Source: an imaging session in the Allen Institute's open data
# A grey-screen state in the inhibitory cells of visual cortex, and three partial lapses into it

The inhibitory neurons in this patch of mouse visual cortex were brighter, on average, when there was nothing to look at. An hour of flashing stripes held about a quarter of them down, mostly near the cortical surface. When the stripes stopped, those cells surged within about two seconds and stayed up, while a smaller, deeper group fell. Three times during the hour the circuit also slid part of the way into this blank-screen configuration while the stripes were still flashing. The mouse itself spent more than half an hour running past orientation changes it could have been rewarded for, although both its cortex and its legs reacted to them.

## The circuit and the experiment

Cortical inhibition comes from several families of cells. From other work, parvalbumin (PV) cells inhibit the cell bodies of excitatory neurons, somatostatin (SST) cells inhibit their dendrites, and vasoactive intestinal peptide (VIP) cells mainly inhibit SST cells, which inhibit them in return. Lamp5 and Sncg cells are common near the surface. In this six-month-old female mouse, all of these families were targeted with the calcium indicator jGCaMP8s. They were seen together but could not be told apart, so every cell-type name attached to a group below is a guess.

The recording covers 881 inhibitory cell bodies in a column of primary visual cortex 400 µm wide. Eight planes, from 46 to 303 µm deep, were each imaged about 9.5 times a second. Activity is given as a percentage of baseline fluorescence (ΔF/F), and changes are percentage points on that scale.

The mouse was at an early stage of learning to detect changes. A grating appeared for a quarter of a second every three quarters of a second, 4,797 times in all, with grey between flashes. On 267 occasions it turned by 90°, and a prompt lick could earn water. Twenty seconds of plain grey opened and closed the session.

The mouse earned 18 rewards and was given 26 free, each just after a change. From minute 15 to minute 48 it ran at a median 37 cm/s, stopping for a free drop about every two minutes, and licked in time for none of the other 168 changes. In the last twelve minutes it caught 11 of 17 changes, but it also licked at 30% of comparable unchanged flashes.

## 1. The flashes hold down a large superficial population

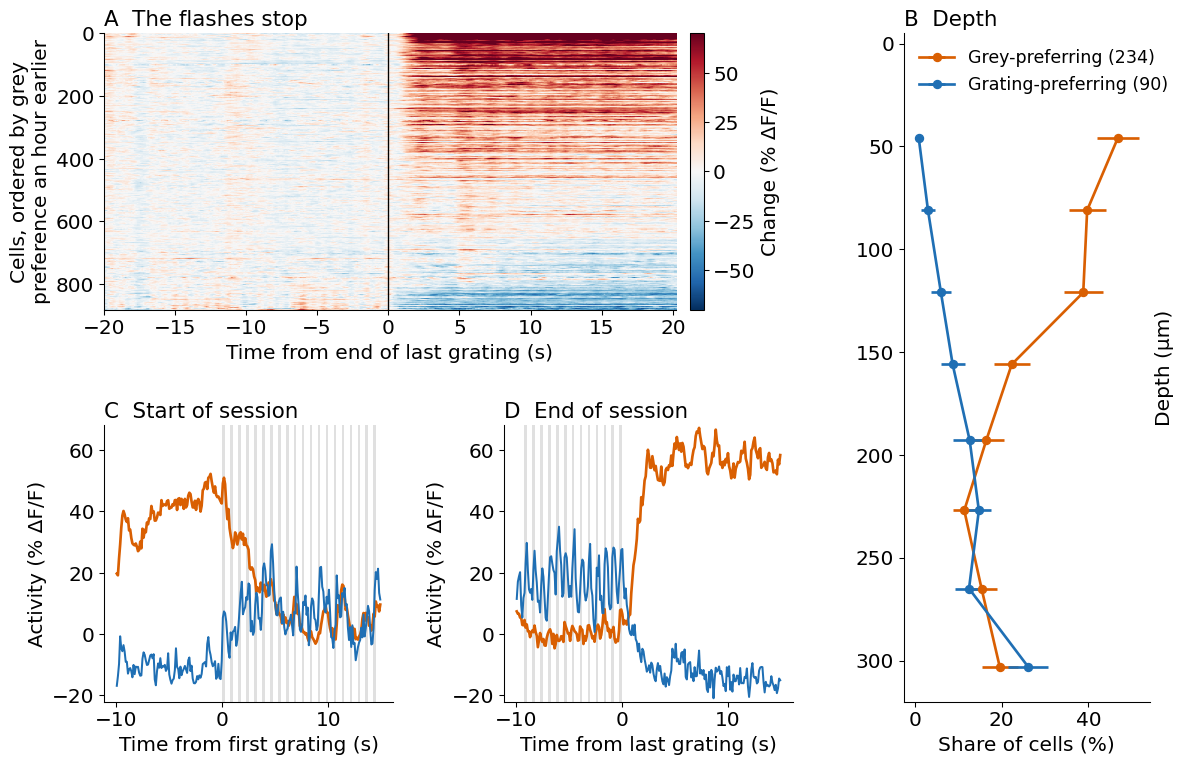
When the last grating disappeared, 234 cells (27%) rose far beyond their usual fluctuations, by a median of 45%. I call these grey-preferring. Another 90 cells (10%), the grating-preferring ones, fell by a median of 27%. The average over all cells rose by 15%. The grey-preferring cells were halfway up about 1.4 seconds after the last grating ended, and they remained high until the recording stopped 20 seconds later. That persistence suggests release from suppression more than brief surprise at a missing flash.

The two groups were stacked in depth. In the top three planes, down to 121 µm, 42% of cells preferred grey and only 3% preferred gratings. In the bottom three, from 227 µm down, the shares were nearly equal, 15% and 17%.

The end of a session happens only once, but the beginning offers an independent test. When the flashes first came on, an hour earlier, 98% of the grey-preferring cells had fallen, against about three quarters of all cells, and 89% of the grating-preferring cells had risen. Running cannot explain both transitions, because the mouse was faster on grey than on gratings at the start, and slower at the end. Arousal was not measured and may contribute. The split does not come from the neuropil, the glowing mesh of inhibitory fibres around each cell. With that signal fully subtracted, the groups numbered 246 and 114.

The likely mechanism is mutual inhibition. VIP cells are known to be suppressed by high-contrast gratings, which excite SST cells (Millman and colleagues, eLife, 2020). Sncg cells are also suppressed by visual stimuli (Bugeon and colleagues, Nature, 2022). The grey-preferring cells here are plausibly a mixture of VIP, Sncg and layer 1 cells, held down by deeper SST cells. Half a second of grey between flashes is apparently too short for them to escape. For these cells, the gap between stimuli is a suppressed state and a poor measure of rest.

The levels of activity changed on grey, but the partnerships between cells largely persisted. Among the 370 cells with the cleanest signals, pairs that fluctuated together during the flashes also did so in 28 seconds of grey (r = 0.44). Equally short stretches of the flash train gave 0.41 to 0.61.

## 2. Three times, the grey-preferring cells escaped during the flashes

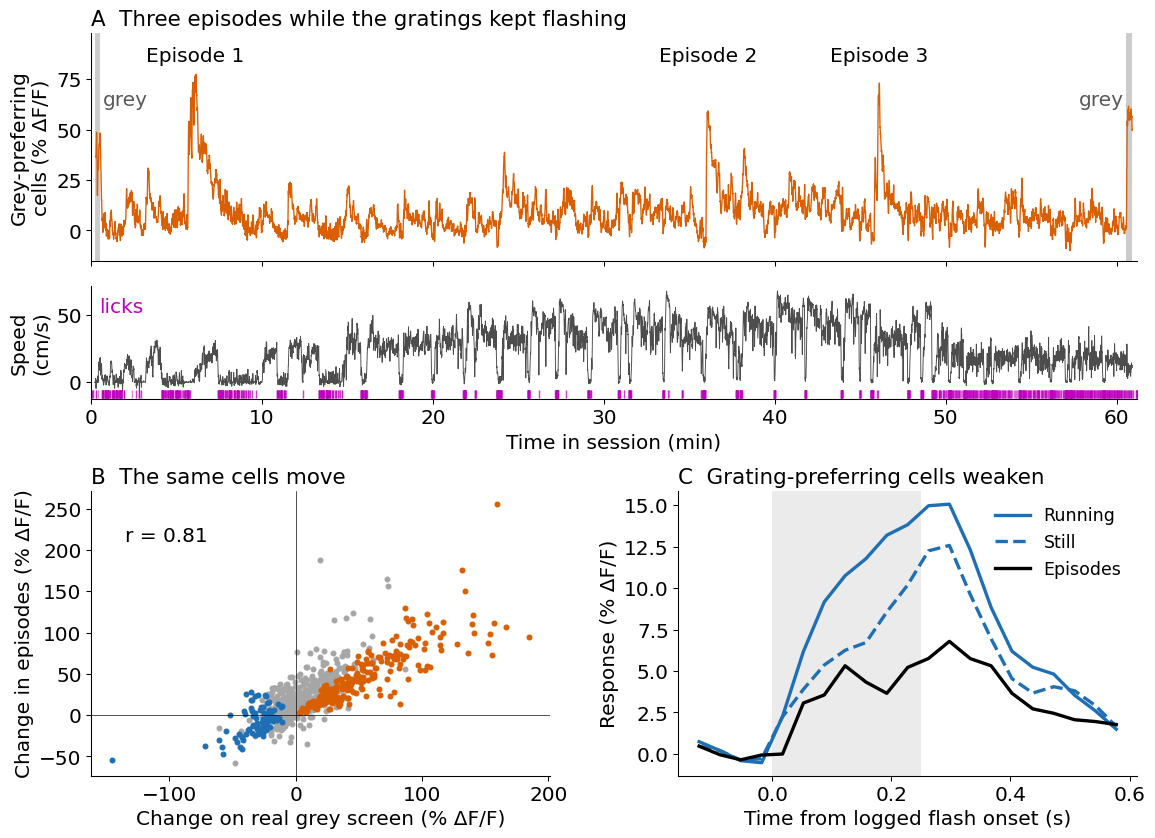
At about 6, 36 and 46 minutes, the grey-preferring cells climbed within a few seconds to the level they reached on real grey, or beyond it. They stayed above half that level for about 66, 26 and 15 seconds, and then subsided gradually. Two lesser surges passed the halfway mark for only a few seconds. The gratings continued on schedule throughout.

The resemblance held cell by cell. Across all 881 cells, the change in each episode matched the change on the closing grey screen with correlations of 0.72, 0.76 and 0.78 (0.81 for their average), and the match appeared in all eight planes. Meanwhile the flash response of the grating-preferring cells shrank from its usual 11.6% to 4.5%.

Locomotion alone does not account for this. The second and third episodes began as the mouse set off after pausing to lick, and it ran at 49 and 30 cm/s during them. But twenty other restarts brought no such surge, and the mouse stood still at the start of the first episode. The pattern that running normally imposes on these cells barely resembled the episodes (r of 0.15 or less). A shift of focus is also unlikely, since it would have no reason to pick out the same cells as a grey screen.

The episodes were not copies of grey, however. The grating's orientation could still be read from the population on 56 of 60 flashes at their height. The steady level of the grating-preferring cells fell by only 4 to 8%, much less than on real grey. And the unclassified majority, which rose by about 5% on grey, rose by 17 to 24%. The grey-screen pattern rode on a general excitation.

One clue points to the eye. The first 45 ms of the neuropil's flash response, the earliest sign of visual drive, dropped from 2.3% to 0.9%. That was lower than in any of 400 comparable samples from the rest of the session. One guess is that a squint, or fluid on the eye, briefly lowered retinal contrast. Weak contrast is just what favours VIP cells over SST cells in the work of Millman and colleagues. Each main surge began within three seconds of licking, although about a third of the session lay that close to a lick. The alternative is a burst of arousal that excited VIP cells directly, which would also fit the general excitation. No pupil or eyelid measurement was available to decide between them. Either way, an unchanged stimulus met two very different arrangements of inhibition.

## 3. Flashes excite most cells, and deep ones tend to rise sooner

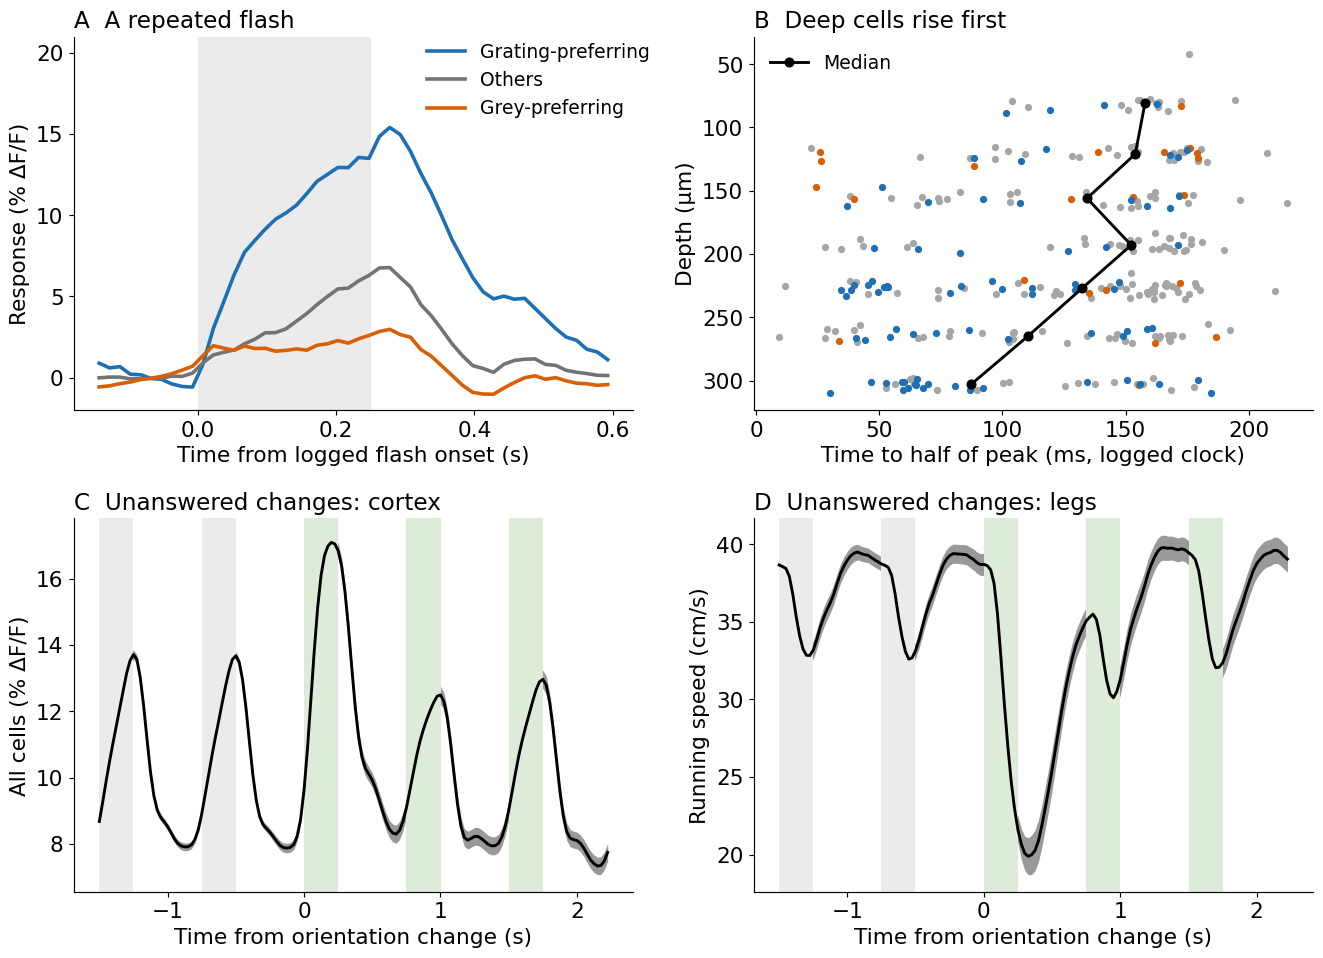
Most cells brightened a little with each repeated flash: 87% rose, by a median of 4%, and 6% fell. These shares depend on how much of the signal is credited to the neuropil. With all of it subtracted, 63% rose and 17% fell. They also mostly describe a running mouse. In the first quarter of an hour, when it alternated between running and rest, the mean response was 4.7% during running and only 1.2% at rest.

Among 297 strongly driven cells, those in the two deepest planes reached half of their peak about 50 ms before those in the top three. The grating-preferring cells led the unclassified majority by about 60 ms. Each cell's timing was repeatable between alternate minutes of the session (r = 0.86), but depth explained only a small part of the spread (rank correlation −0.26). Early risers occurred at nearly every depth, making up a quarter of the driven cells in the top three planes and over half in the deepest two. The tendency fits visual input arriving in layer 4 and lower layer 3 and recruiting superficial inhibition through local excitatory cells. Only these relative times are trustworthy. The earliest response coincided with the logged flash onset, which is too soon and suggests a fixed clock offset.

Single flashes gave a misleading picture of the grey-preferring cells. Three quarters of them counted as excited by a flash, or 38% with full neuropil subtraction. Yet the group's median flash response was 1.7%, a ripple on top of a sustained suppression of 45%. VIP cells in trained mice are known to ramp up before each familiar image (Garrett and colleagues, eLife, 2020). Here roughly a third of the grey-preferring cells crept up over the last 0.3 seconds of each gap, but only by about 2%. That may be recovery from the previous flash rather than anticipation.

## 4. Inhibitory cells distinguish gratings that the task treats as equivalent

The four gratings were labelled 0°, 90°, 180° and 270°. They make up only two orientations, and the mouse was never asked to tell a grating from its half-turned twin. The cells did so anyway. While 55% distinguished the two orientations, 42% distinguished 0° from 180° and 63% distinguished 90° from 270°.

The differences were small, with medians of about 5% in those cells, but they repeated in separate portions of the session (r = 0.79 to 0.91). Together the cells identified which of the four gratings was on the screen on 93% of held-out repeated flashes, and on 92% with the neuropil fully subtracted.

Turning a stationary grating by half a circle can only move its light and dark bars. I therefore infer that these cells are sensitive to where the bars fall, although the images themselves were not available to check. Interneurons are generally thought to pool many nearby excitatory cells. In a patch that views a small part of the screen, such pooling could blur orientation while preserving whether a bright bar, a dark bar or an edge covers that spot.

Even the suppressed cells carried this information. The grey-preferring group alone identified the grating on 83% of flashes. After a change, its cells' overall brightness took several flashes to reflect the new orientation, yet their response to the very first new flash already signalled it 86% of the time, close to the grating-preferring group's 90%. The new signal thus arrived at once, while the old one faded slowly. The whole population also identified the grating on 90% of the grey gaps. Lingering calcium could produce both effects, so neither is evidence of memory.

## 5. Unanswered changes reached both the cortex and the legs

There were 176 changes during running with no lick or reward nearby (panels C and D above, with the new grating in green). The mean response to these was 8.5%, against 5.0% for the flash just before. It was reliably larger in 38% of cells and smaller in just over 1%; with full neuropil subtraction, 22% were still enhanced. Both groups took part. Grating-preferring cells went from 12 to 18%, and grey-preferring cells from 2.3 to 4.8%. The boost lasted one flash, and the next response was only 3.6%. The 18 changes that earned a reward evoked 9.5%, not much more than the unanswered ones.

The mouse also braked. An ordinary flash slowed it by about 6 cm/s. An unanswered change cut its speed from 39 to 21 cm/s within half a second, after which it ran on. Its long failure to lick was therefore not a failure to register the change.

Braking does not explain the neural boost. The 27 changes with little or no braking still evoked 7.2%, whereas 221 repeated flashes with hard braking evoked 4.7%. Among the changes, larger responses did go with harder braking (rank correlation 0.35), which need not be causal.

The simplest mechanism is adaptation. Repetition weakens the inputs that carry one grating, and the new grating arrives through rested ones. On this reading, the sensory signal needed for the task was already present, and what was missing was the motivation or the learned link to licking. The braking could be either a reflex or an early sign of expecting water.

## 6. A pause to drink quiets inhibitory cells on two timescales

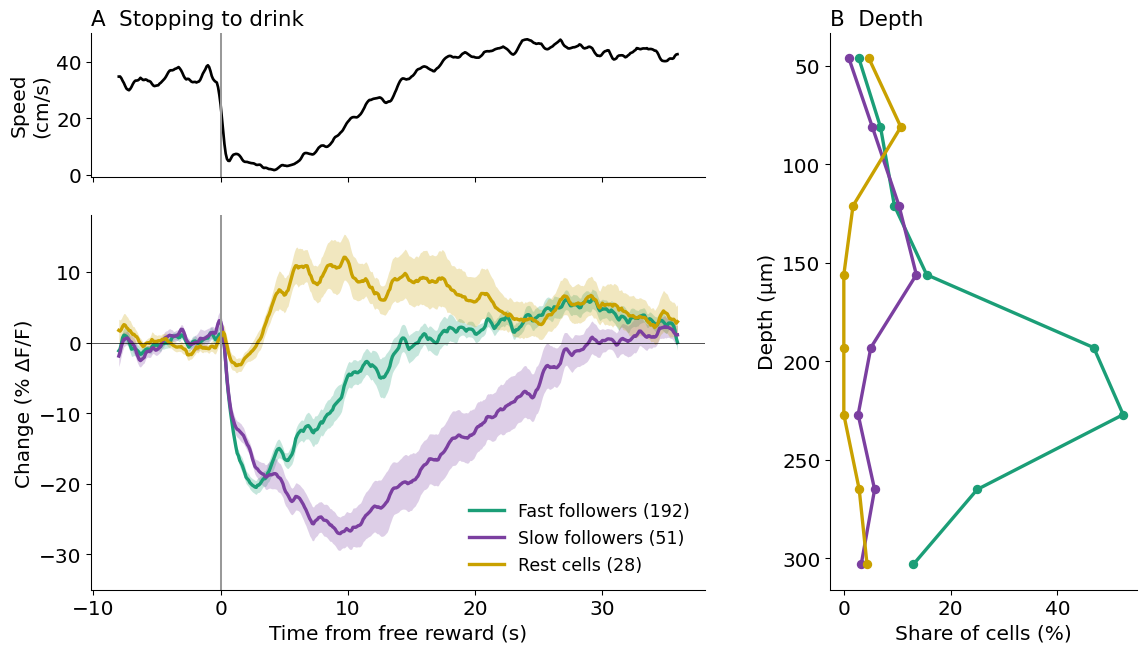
The free rewards in mid-session interrupted steady running again and again. Over 15 such pauses, speed fell from 34 to 3 cm/s and took about ten seconds to recover halfway. Two thirds of the cells (593) dimmed, and only 27 brightened.

Across the session, 327 cells clearly followed running, with a continuous range of delays. At one end, 192 fast followers tracked it within about a second. During a drink they fell by 21%, reaching bottom at 2.8 seconds. They were concentrated in a narrow band, making up half of all cells at 193 to 227 µm but under 7% in the top three planes.

At the other end, 51 slow followers reflected running averaged over about 5 to 15 seconds. They kept falling until 9.4 seconds, by which time the mouse was already moving again, and they lost 27%. They recovered halfway at 18 seconds, ten seconds after the fast cells. They lay higher, at a median depth of 156 µm, and barely responded to flashes. Groups chosen from the first quarter of an hour alone reproduced these timings in the later pauses.

Another 28 cells preferred rest. After a brief dip, they rose by about 12% during the pause. Nineteen of them lay in the top two planes, in or near layer 1. All three groups moved in the same directions when the mouse stood still without licking, so water itself is not required.

Fast followers may inherit the activity of the local excitatory network, as PV cells are thought to do. Slow followers may track a neuromodulator such as acetylcholine. Bugeon and colleagues found that a subtype's preference for running or rest goes with its acetylcholine receptors, and that some superficial subtypes prefer rest. There is a duller possibility for the slow cells. They were brighter than the fast ones (1.57 against 1.34 times their surroundings), and a heavy load of indicator can slow a calcium signal.

A cell's relation to running said little about its preference for grey (r = 0.16). Movement and vision therefore sort these cells differently, although they interact, since flash responses were much larger during running.

## 7. Almost no cell was indifferent to the screen

Only 58 cells lacked a response locked to the flash. Of these, 47 still held different steady levels under different gratings, and 30 were grey-preferring. Just five of the 881 showed no effect of flashes, grating identity, changes or grey. With the neuropil fully subtracted, about a fifth of cells lacked a flash response, but still only 3% showed no effect. Thousands of repetitions reveal very small effects, and cells that never lit up may have gone undetected. Even so, most of the apparently unresponsive cells were responding on a timescale longer than one flash. Slow integration of inhibition from tuned neighbours could produce this behaviour, as could a sluggish calcium signal.

## What this session adds

In this one mouse, on one day, the large calcium signals in inhibitory cells were slow ones. A flash moved a typical cell by about 4%. A pause in running moved the cells that follow it by 20% or more, and removing the stimulus moved a quarter of the population by about 45%. These influences had different homes: preference for grey near the surface, fast coupling to running around 200 µm, and quick flash responses most often in the deepest planes. Molecular identification of the same cells would test whether those layers correspond to the known inhibitory families. A view of the eye would help show whether the three lapses began there or in the brain.

